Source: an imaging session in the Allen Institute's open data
# When the mouse walks, layer 5 cell bodies surge and their apical trunks gain less

A layer 5 pyramidal neuron listens in two places. Its cell body and basal dendrites gather input deep in the cortex, while a thick apical trunk climbs towards the surface, where feedback from other areas arrives. Spikes travel back up this trunk and can meet that feedback. Because these cells carry much of the cortex's output, the exchange between their two ends matters well beyond the patch of tissue they sit in.

In this recording from the primary visual cortex of one mouse, 21 such neurons could be followed in both the cell body and the lower trunk. When the mouse broke into a slow walk, the largest calcium events in the population's cell bodies became six times more frequent. The trunks grew more active too, but for a cell-body event of a given size they showed about a quarter less calcium signal than at rest. That is unexpected, since published work finds the coupling unchanged by locomotion.

The population held two further surprises. A minority of cells tilted it towards faint front-to-back motion, a bias previously reported in the upper layers but not in layer 5. And after a strong, slow grating ended, it fell quieter than it was in front of an empty screen.

## The cells and the experiment

The mouse was a female nearly four months old, whose Rbp4-Cre line placed the calcium indicator GCaMP6f in layer 5 excitatory neurons. The line includes cells that project within the forebrain and cells that project to the brainstem, and the two cannot be told apart here. Eight stacked planes, each 400 µm wide and between 250 and 413 µm deep, were imaged 9.5 times a second for 63 minutes. The top two planes cut mostly through apical trunks. The lower six held 237 cell bodies, with neurons that appeared in several planes counted once.

There was no task. The mouse stood head-fixed on a disc and saw 1,091 drifting gratings, each lasting two seconds and followed by one second of grey. They moved in eight directions and varied either in contrast (5 to 80%) or in drift rate (1 to 15 cycles per second, Hz). Six minutes of grey screen divided the session in half. The tissue began to respond within about 0.1 s of a strong grating's appearance.

The mouse walked for 9% of the time, in 23 bouts, at a median of only 3 cm/s, nearly always while gratings were being shown. Visual results below come from rest unless stated otherwise. Signal sizes are percent brightening over a cell's baseline, with background glow and slow drift removed.

## 1. Visible activity is rare and unevenly shared

The median neuron produced 0.6 calcium events per minute, counting only transients five times larger than its noise. The busiest produced 4.4. The most active fifth of the cells supplied 52% of all 14,237 events, while 43 cells gave fewer than ten each in the whole hour. The median event was a brightening of 125%, and one in a hundred exceeded 720%.

Even a slow grating at 80% contrast drew an event from only about ten of the 237 neurons, twice as many as two seconds of grey. A tuned cell shown its best grating, chosen from the other half of the session, answered with an event on 21% of trials on average.

These are not firing rates. In upper-layer neurons imaged under typical population conditions, often fewer than 10% of single spikes are detected (Huang and colleagues, 2021, eLife). The events here are probably bursts and dense runs of spikes, standing above a background of firing that cannot be seen.

## 2. A slow walk multiplies the largest events

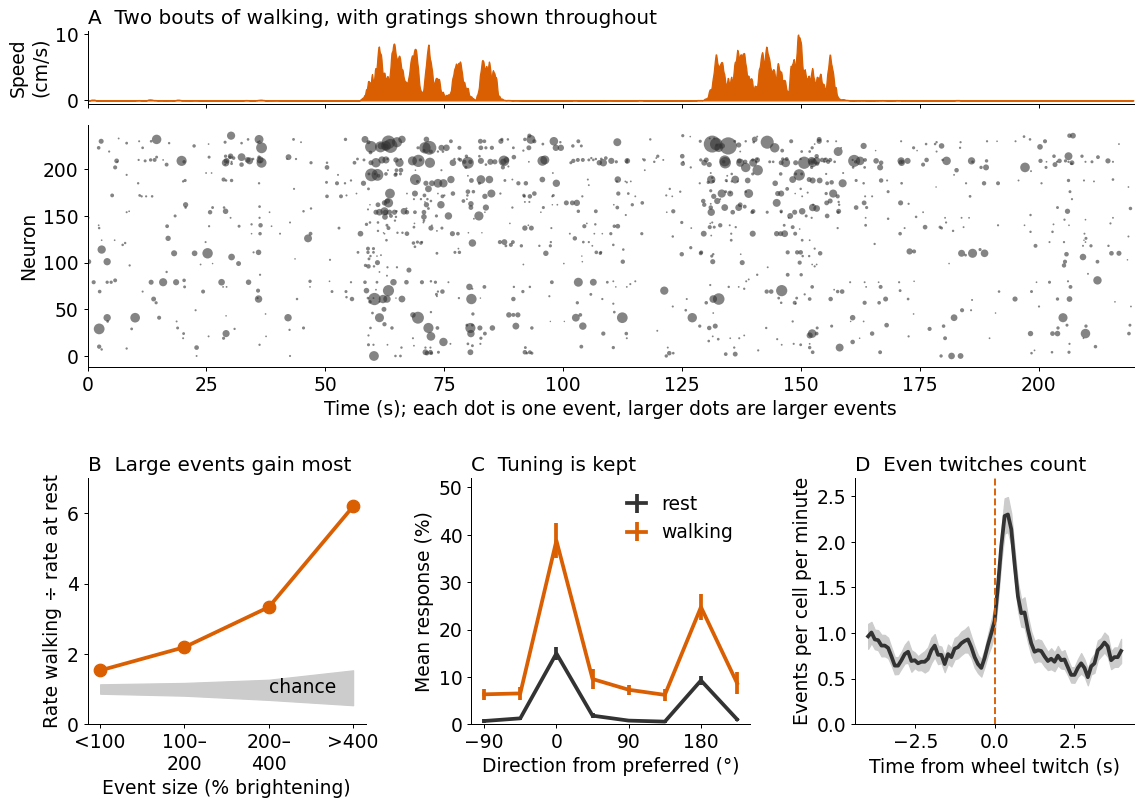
Walking raised the event rate from 0.85 to 1.99 per cell per minute, and the rate rose above that of the surrounding rest in every one of the 23 bouts. The gain depended steeply on event size (panel B). Events below 100% became 1.5 times more frequent, and events above 400% became 6.2 times more frequent. The 9% of the session spent walking held 36% of these giant events.

Individual neurons enlarged their events. Of 127 cells with enough events in both states, 111 had larger ones during walking, by a median factor of 1.45 across all 127. Overall, 120 of the 237 neurons were significantly more active during walking and fewer than a tenth were less active. Movement of the image explains little of this, since downward deflections of event size were some fifty times rarer than upward ones during walking.

Tuned cells kept their preferences (panel C). Their mean response to the preferred direction grew from 15% to 39%, and the response at right angles grew from 1% to 7%. Walking thus both multiplied the response and added to it. The population also became more informative. Across the contrast series, the direction of a grating could be read from it on 92% of walking trials and 77% of resting trials.

Very little movement was needed. After 95 isolated twitches that moved the disc about 2 mm, the event rate doubled for a second, peaking at 0.4 s (panel D). Most of the walking effect was already present at 1 to 2 cm/s. This looks more like a change of state than a measure of speed. Arousal-related transmitters such as acetylcholine, together with motor-related input, probably bring the cells nearer threshold and prolong their firing. No pupil measurement was available, so arousal and movement remain entangled.

## 3. The lower trunk echoes small and large events in proportion

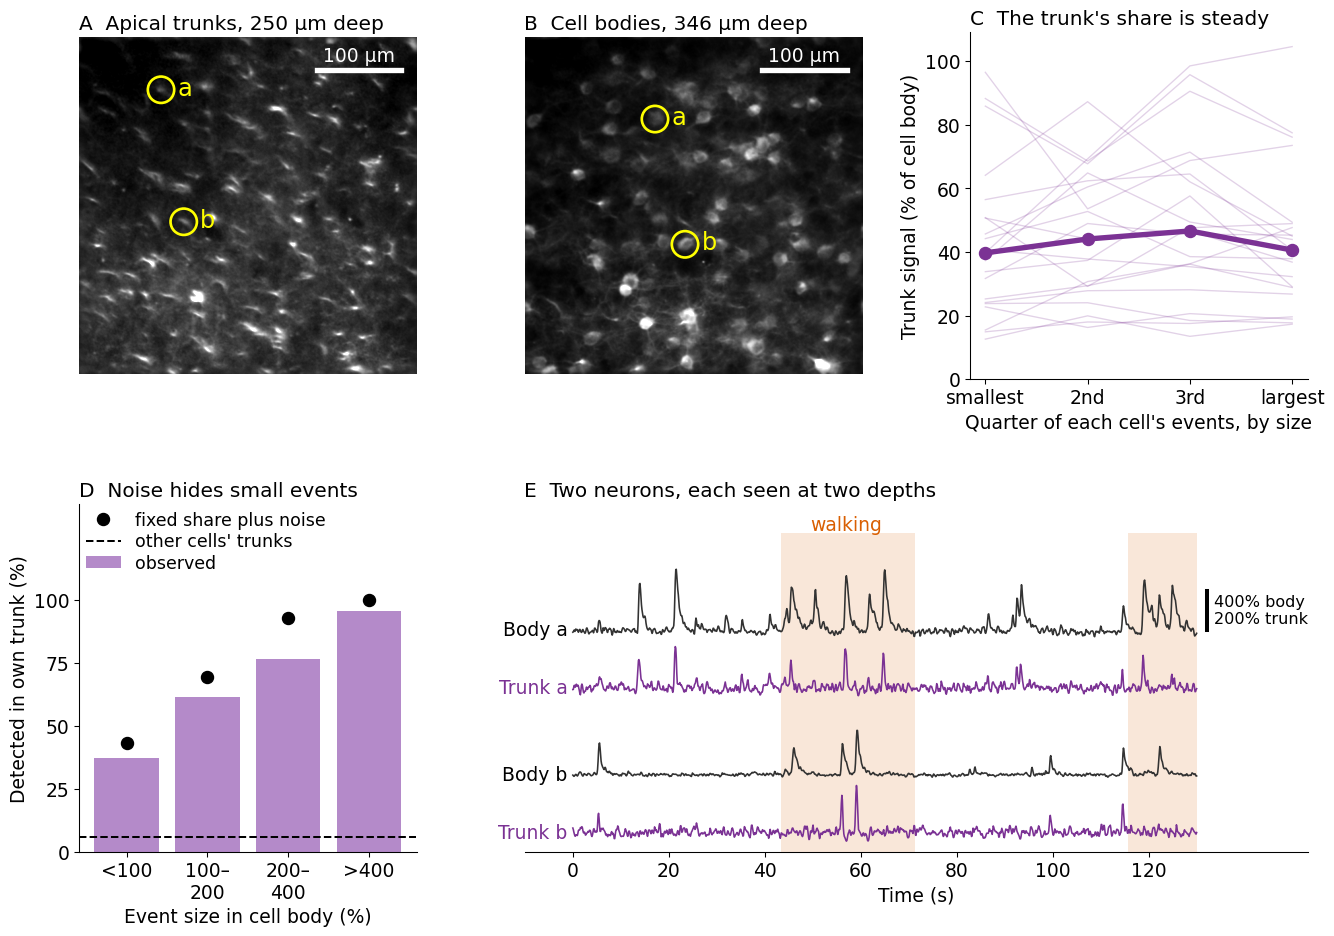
The apical trunks crossed the imaging planes at a common slant, appearing as parallel streaks (panel A). Following that slant downward led to cell bodies that flashed at the same moments (panels B and E). Of 371 candidate pairings along the slant, 38 were tightly synchronous. Of 1,077 pairings in three other directions, none was. After repeats were removed, this left 21 neurons with a trunk site 78 to 182 µm from the cell body, typically 114 µm. Their identity rests on geometry and timing, which favours well-coupled cells.

The typical trunk brightened 40% as much as its cell body during the smallest quarter of that cell's events, and 41% as much during the largest (panel C). Small echoes were simply harder to see. The trunk rose clear of its noise in 37% of cell-body events below 100% and in 96% of those above 400%, close to the 43% and 100% expected of a fixed share, though middling events fell further short (panel D). Other neurons' trunks were active at those moments only 6% of the time. In the opposite direction, the typical cell body accompanied 88% of its trunk's events. Large shared events were briefer in the trunk, lasting about 0.33 s at half height against 0.46 s in the cell body.

The likely source of the echo is spikes travelling back from the cell body and opening calcium channels as they pass. Over this short distance, small events showed no special tendency to fail. Losses mount farther up: Francioni, Padamsey and Rochefort (2019, eLife) estimated that about 40% of cell-body events never reach the far branches near the surface. The distant dendrites, not imaged here, can also fire calcium spikes of their own, triggered in slices by bursts of about 90 spikes per second (Shai and colleagues, 2015, PLoS Computational Biology).

## 4. During walking, the same cell-body event brings less to the trunk

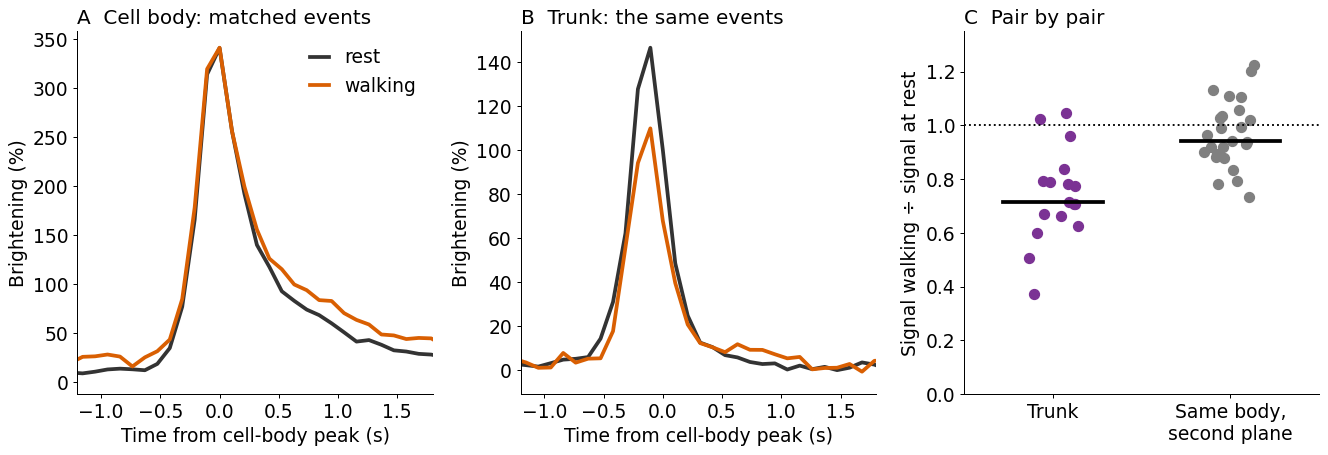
The trunk's share did depend on what the mouse was doing. Seventeen neurons had events of matching height in both states, 243 of them during walking. In 15 of these neurons the trunk signal was smaller during walking. The median ratio was 0.71, with a 95% interval of 0.66 to 0.79. None of 1,000 time-shifted versions of the walking record gave so low a value. Pooled over neurons, cell-body events of 200 to 400% appeared in the trunk 83% of the time at rest and 52% during walking. Larger ones nearly always appeared in both states (98% and 92%).

The obvious worry is that walking shakes a thin dendrite out of view. But the trunks' brightness between events differed by less than 1% between the states. Cell bodies seen in two planes, compared in the same way, gave a ratio of 0.94, not reliably different from one (panel C). The trunk's shortfall also survived without correction for background glow (0.76), among events close together in time (0.69), among events during gratings alone (0.71), and in both halves of the session.

The trunks were not shut down. Their events became 1.5 times more frequent during walking, nearly matching the 1.6 of their own cell bodies. They fell behind in size: trunk events grew about 1.4-fold and cell-body events about 1.7-fold.

Two mechanisms could produce this. The first is a change in firing pattern. Across the population, walking events rose 6% more slowly than resting events of equal height, and were surrounded by 21% more total signal. A longer, slower train of spikes might fill the cell body with calcium while building up less in the trunk, whose signal fades faster. The dendrite itself need not change. In support, the shortfall shrank and lost significance when events were matched on steepness of rise alone (0.88). It persisted, however, when they were matched on both steepness and height (0.79).

The second is inhibition. Somatostatin interneurons inhibit apical dendrites, and in the upper layers they become more active during locomotion when a visual stimulus is present (Pakan and colleagues, 2016, eLife). They could trim the returning spikes. Both accounts are guesses, since neither spikes nor interneurons were recorded. Francioni and colleagues found no effect of locomotion on coupling, so this result from one slowly walking mouse needs repeating.

## 5. A minority of cells favour faint front-to-back motion

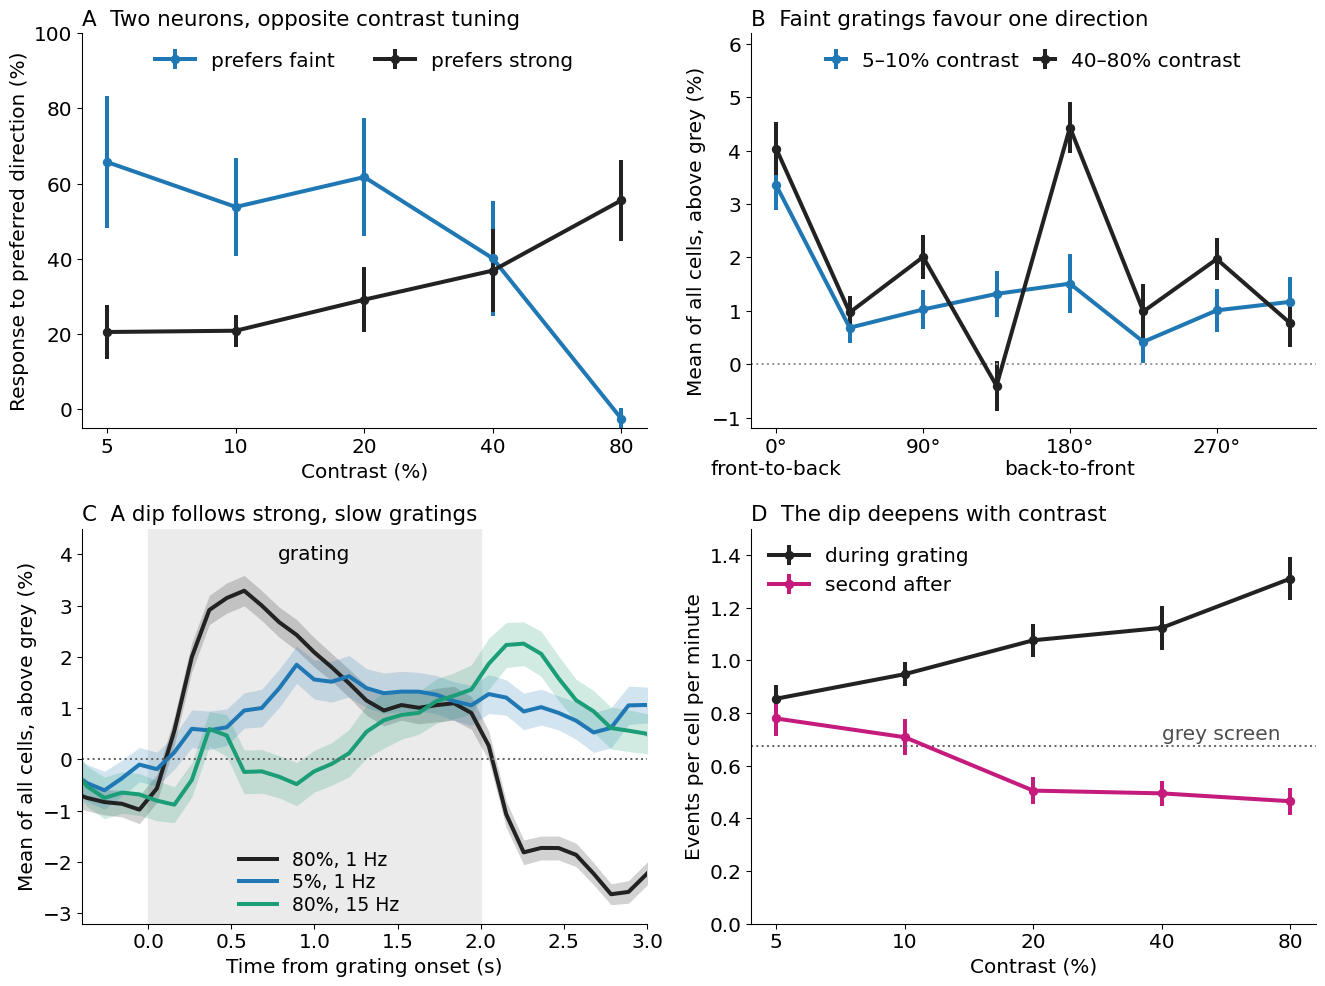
In most respects the neurons were ordinary visual cells. Of the 237, 164 (69%) distinguished among the gratings. Their tuning was narrow, with the average response falling to about a tenth only 45° from the preferred direction. Most also answered the opposite direction. Slow drift worked best: 95 cells were tuned for direction of motion at 1 Hz, 70 at 4 Hz and 29 at 15 Hz. Together the cells identified the direction of a strong, slow grating on 87% of trials. They still managed 45% at 5% contrast, where guessing gives 12.5%.

Strong gratings drove the population best in the two horizontal directions, 4.0% above the grey-screen level for front-to-back motion and 4.4% for back-to-front, assuming the usual screen layout (panel B). Faint gratings of 5 to 10% contrast gave 3.3% for front-to-back motion and no more than 1.5% for any other direction. Of the cells with a reliable direction preference at low contrast, 16 preferred front-to-back, twice as many as any other direction. Ten cells supplied about two thirds of the bias, which was clear in the first half of the session and marginal in the second.

Most cells with a contrast preference favoured strong gratings: 73 did so. But 11 responded better to faint ones (panel A), where chance would give about four, and eight of those preferred front-to-back motion. Without the 11, a smaller bias remained, though front-to-back no longer reliably beat back-to-front.

Millman and colleagues (2020, eLife) described this same preference in VIP interneurons, which release pyramidal cells from inhibition, and in layer 2/3 pyramidal cells. They found no direction bias in deeper layers, and layer 5 cells almost all preferred high contrast. In this mouse a few layer 5 cells carried the upper-layer signature. They may inherit it through the strong descending connection from layer 2/3. Front-to-back is the way the world slides past an advancing animal, yet the bias was present while the mouse stood still.

## 6. A strong grating leaves a lull behind it

On the long grey screen, the cells produced 0.67 events per minute. A strong, slow grating doubled this to 1.35. In the second after the grating vanished, the rate fell to 0.44, a third below the grey level (panels C and D). The lull appeared in all four stimulus blocks and depended on what had just been shown. The rate was 0.78 after a 5% grating and 0.51 after a 20% grating. After a strong grating at 15 Hz it was 0.66, and average fluorescence briefly rose instead of falling.

Fatigue of the responding cells is an unlikely explanation. Tuned neurons were subdued even by gratings at right angles to their preference, which did not drive them, giving 0.35 events per minute after a strong one against 0.65 after a faint one. Forty-nine cells were individually dimmer after strong gratings than after faint ones, and only one was brighter. The surrounding mesh of labelled dendrites and axons dimmed by about 1%. Increased blood flow could contribute to that, but so slight a shadow could hardly hide a third of the events.

The lull therefore seems to belong to the network. One plausible account is that a strong grating builds up inhibition, or wears down shared excitatory input, and that this outlasts the visual drive. It carried over only weakly. The next grating evoked somewhat less fluorescence at first, but not detectably fewer events.

## 7. The grey screen has its own active cells

Seventy-three neurons did not distinguish among the gratings. Thirty-four of them were nearly silent, and deep, dim cells were over-represented among the untuned, so some may merely have been hard to see. The other 39 were clearly active, and strong, slow gratings halved their rate. On trials not used to classify them, such cells averaged 1.1 events per minute on grey and 0.5 during these gratings. Tuned cells did the reverse, more than doubling their rate. Just 15 clearly active cells showed no sign of any visual influence, whether at onset, during the grating or afterwards.

More generally, a cell's activity on grey was only a loose guide to its activity during gratings. The rank correlation was 0.42 across all cells and 0.18 without the nearly silent ones, although each rate was repeatable in itself (0.61 and 0.85). Averaged over all directions, strong gratings significantly raised the signal of about 30 cells and lowered that of about as many, compared with faint or blank trials.

A stimulus thus changes which neurons are active as well as how many. The likely mechanism is broad inhibition, which only cells with well-matched excitation overcome. What drives the grey-screen cells is unknown, and a stimulus not shown here might suit them well.

## 8. At rest, neighbours act almost independently

When the same grating was repeated, the fluctuations of two active neurons correlated by only 0.03 on average. This fell little with distance, from 0.035 for cells 40 to 100 µm apart to 0.028 beyond 200 µm. The strongest shared pattern explained 4% of trial-to-trial variation, against 1% by chance. Measurement noise makes these values underestimates.

Cells preferring the same orientation shared a little more variability than cells preferring perpendicular ones, 0.039 against 0.026. On the grey screen no difference was detectable, 0.031 against 0.030. Six minutes of rest thus gave no evidence that similarly tuned groups come alive on their own.

Small gatherings did occur. On grey, six or more cells produced events within the same half second 1.8% of the time, about six times the chance level. Yet at no point in the session did more than 19 of the 237 do so. A weak common drive, such as the one that accompanies twitches, could explain this. The extra sharing between similarly tuned cells probably comes from common visual input.

## What the session suggests

In this mouse, the picture on the screen selected which few layer 5 neurons produced large events, and the animal's state strongly influenced how large those events were. Walking multiplied the event rate by about as much as a strong grating did. It also made cell-body calcium a state-dependent guide to calcium only a tenth of a millimetre up the trunk. Whether that reflects a different pattern of spikes or a less responsive dendrite, and whether it extends to the distant branches where feedback arrives, remains open.

